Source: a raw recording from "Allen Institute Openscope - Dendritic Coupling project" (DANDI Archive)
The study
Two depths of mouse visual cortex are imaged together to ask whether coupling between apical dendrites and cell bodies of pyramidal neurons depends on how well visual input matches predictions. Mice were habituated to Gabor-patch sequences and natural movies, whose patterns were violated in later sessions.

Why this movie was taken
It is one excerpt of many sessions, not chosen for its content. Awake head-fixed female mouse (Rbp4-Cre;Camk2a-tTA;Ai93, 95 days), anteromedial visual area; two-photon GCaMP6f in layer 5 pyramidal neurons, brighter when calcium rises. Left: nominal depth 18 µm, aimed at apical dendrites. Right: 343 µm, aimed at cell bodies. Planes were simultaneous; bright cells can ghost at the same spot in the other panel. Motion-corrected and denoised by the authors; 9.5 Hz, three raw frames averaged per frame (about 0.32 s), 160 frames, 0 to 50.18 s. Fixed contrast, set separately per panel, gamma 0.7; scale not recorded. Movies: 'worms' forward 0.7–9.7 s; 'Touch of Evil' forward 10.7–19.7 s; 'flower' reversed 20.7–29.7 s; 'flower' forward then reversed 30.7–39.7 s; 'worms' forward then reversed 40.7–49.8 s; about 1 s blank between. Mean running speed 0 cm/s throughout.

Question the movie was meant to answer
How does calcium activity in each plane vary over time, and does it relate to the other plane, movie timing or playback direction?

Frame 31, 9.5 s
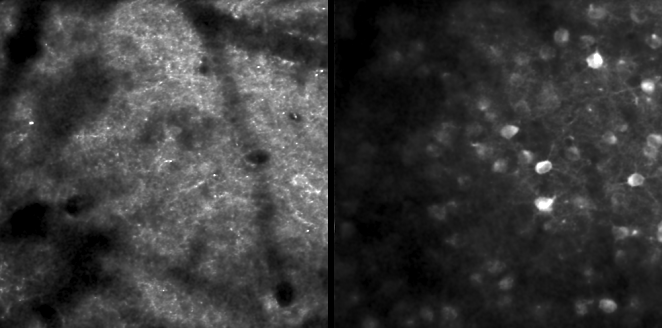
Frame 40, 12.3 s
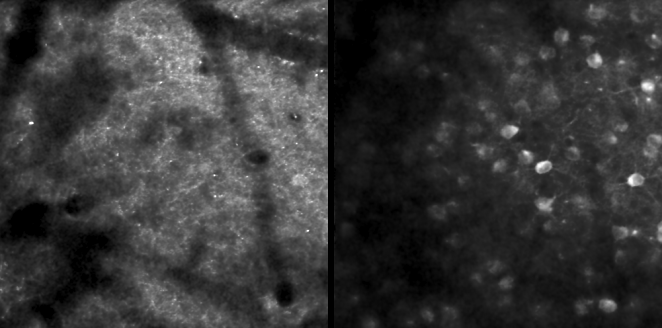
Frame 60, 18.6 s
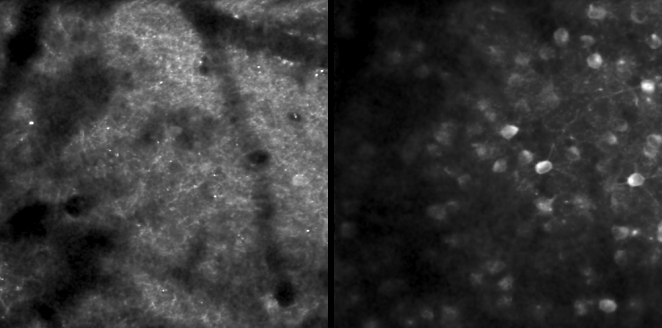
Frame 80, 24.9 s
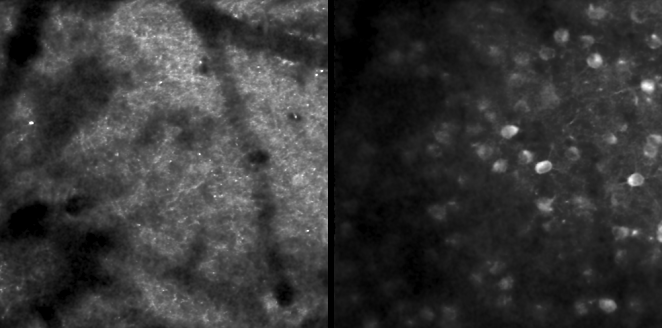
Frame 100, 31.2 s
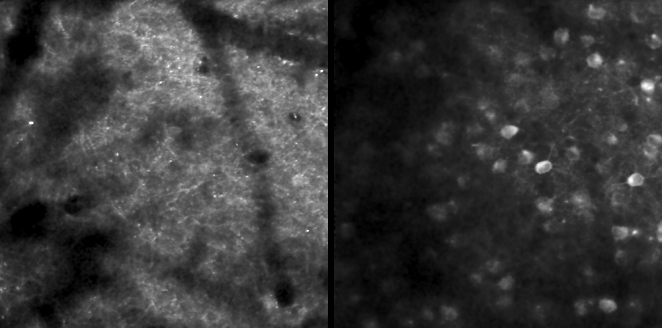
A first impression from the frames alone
One neuron's bursts appear to recruit its tuft steeply, as if past a threshold. Frames: the oval soma brightens at 8.8 and 19.9 s with no clear branch set, saturates at 34.1-34.4 s with faint branches, and at 44.5-44.8 s saturates with proximal dendrites and widespread bright branches. By the notes' ghost measurement, the soma was about twice as bright on the last occasion and the branches over four times. Established knowledge: bursts can trigger dendritic calcium spikes, which makes recruitment nonlinear. Inference: the same cell may switch between attenuated and regenerative tuft invasion within one minute.

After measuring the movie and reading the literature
One neuron's bursts light far branches unequally
In seven bursts of one deep brain cell over two days, one set of surface branches lit strongly in three, faintly or doubtfully in three and not at all in one, although that last burst was larger than one with faint branches.

First, what could not be tested: no trunk joins soma to branches, the soma is clipped, and there are only seven bursts of one cell. A threshold, a dendritic spike and the direction of cause are therefore unproven.

The observation stands. The oval layer 5 soma brightens at 8.8, 19.9, 34 and 44.8 s. Using its ghost and thin proximal dendrites as proxies, the soma rose 1.8- to 2.1-fold between the last two bursts while the branches rose 4.2-fold. The first two bursts are not quite branch-free: the same pattern is faintly present (0.30 and 0.38; non-burst maximum 0.26), though a nearby cell confounds the second. Some branches at 34-35 and 44.8 s behave like other cells' and were excluded.

These four bursts do not need a threshold. Their slope of 1.9-2.5 is about the cooperativity published for GCaMP6-type probes.

The same cell appears three days later in rec_15985462 with three bursts. With a mask drawn only from the main movie, frame 70 gives branches of 58, frame 60 gives 9.5 and frame 128 gives -1.3 (null SD 2.2). Frame 128 is larger than frame 60 by each peak proxy, and 53-82% of frame 70, but 0 of 13 segments respond, against 4 and 7. Focus is normal there and nine mask offsets agree. Indicator steepness predicts 14-37. So one burst of seven departs from a fixed soma-to-tuft relation.

Counted together, 3 of 7 bursts light the tree strongly, 3 faintly or doubtfully, and 1 not at all. That looks graded with one failure, not cleanly all-or-none. The integrated measures are mixed: the far-side ghost at 128 is smaller than at 60, the proximal dendrite about equal to 70.

Ownership is inferred. No non-burst frame of 230 shows the pattern above 0.27, and the neighbour fires alone without it. An unseen synchronous cell remains possible. In 3 of 3 strong events the tuft is nearer its peak than the soma in the first frame, so 'bursts recruit the tuft' is not favoured; thin-branch kinetics could explain it.

Denoising and three-frame averaging could weaken small or brief tuft signals and blur order; the panel contrast clips the soma; a 50 s excerpt limits the count. None readily makes a tree appear at 70 and vanish at 128.

Francioni and colleagues already reported somatic events, some large, that fail to reach the tuft. What is left is one re-found AM cell in two widely spaced planes. No paper on this dataset was found.

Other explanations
1. GCaMP6f nonlinearity alone. Main-movie slopes of 1.9-2.5 match published Hill coefficients of about 2-3 (PMC5138832), and frame 60 is close to its prediction (9.5 seen, 12.5-15.5 predicted). So 6 of 7 bursts do not need a threshold (the 19.9 s burst is too faint and contaminated to test). Frame 128 departs: -1.3 seen, 28-37 predicted, or about 14 using the ghost's far side (71/133; my arithmetic). About 25%.

2. The branches belong to another co-firing cell, in or out of view. For: three other somata jump at frame 108; the neighbour rises at 70 and may enlarge the proxies there. Against: the neighbour's solo firing shows no tree; only the oval and one faint cell jump at 142. About 15%.

3. Clipping, ghosting, gamma. Soma clipping was bypassed and ghosts masked; a ghost has the soma's shape. Clipping at 143 makes the true main-movie slope shallower. About 2%.

4. Focus shift or misregistration. Local focus at 128: 0.978 (mean 0.971) shallow, 0.99 (mean 0.956) deep; 9 offsets agree. About 2%.

5. Denoising or averaging. Could smooth weak or brief tuft signals; raw data not available here. About 3%.

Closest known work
Nearest: PMC6974354 (Francioni 2019; opened). SAME: awake mouse L5 soma, trunk and tuft; 39% of somatic events undetected in tuft, mostly small, but relatively large somatic transients also failed distally; tuft events tuft-wide and nearly always somatic. DIFFERS: V1, GCaMP6s pairs about 170 µm apart at 4.8 Hz. LEFT AS NEW: one AM cell with GCaMP6f, planes nominally 325 µm apart, re-found after 3 days. Beaulieu-Laroche 2019 is known to me only through that text.

PMC5138832 (passages opened): Hill coefficients of about 2-3.

PMC8060029 (passages opened): peak ΔF/F about linear over 1-5 spikes in L2/3 somata, including Ai93 lines.

PMC10860604 (passages opened): calls for simultaneous multiplane imaging.

PMC4358988 (not opened; abstract seen): bursting as coincidence detection in V1 L5 cells.

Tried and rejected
My first draft called recruitment near all-or-none. Withdrawn: the pattern scan shows faint tree signals in smaller bursts.

Direct soma amplitude: clipped. Right-panel halo: slopes of 5-9, out of line with other proxies and reported as unreliable. Whole lit area as one tree: other cells' segments removed. Mask built partly from frame 70: circular; main-only mask quoted. Frames 151-153: different branches crossing the mask (r 0.06). Ghost rises at 129-130: overlying branches. Proximal dendrite summed over 5 frames is equal at 70 and 128 (152 v 159), so it cannot rank them. Frame 70 focus score falls (0.897) because branches light up, so focus there is not independently checked. Movie direction: too few bursts.

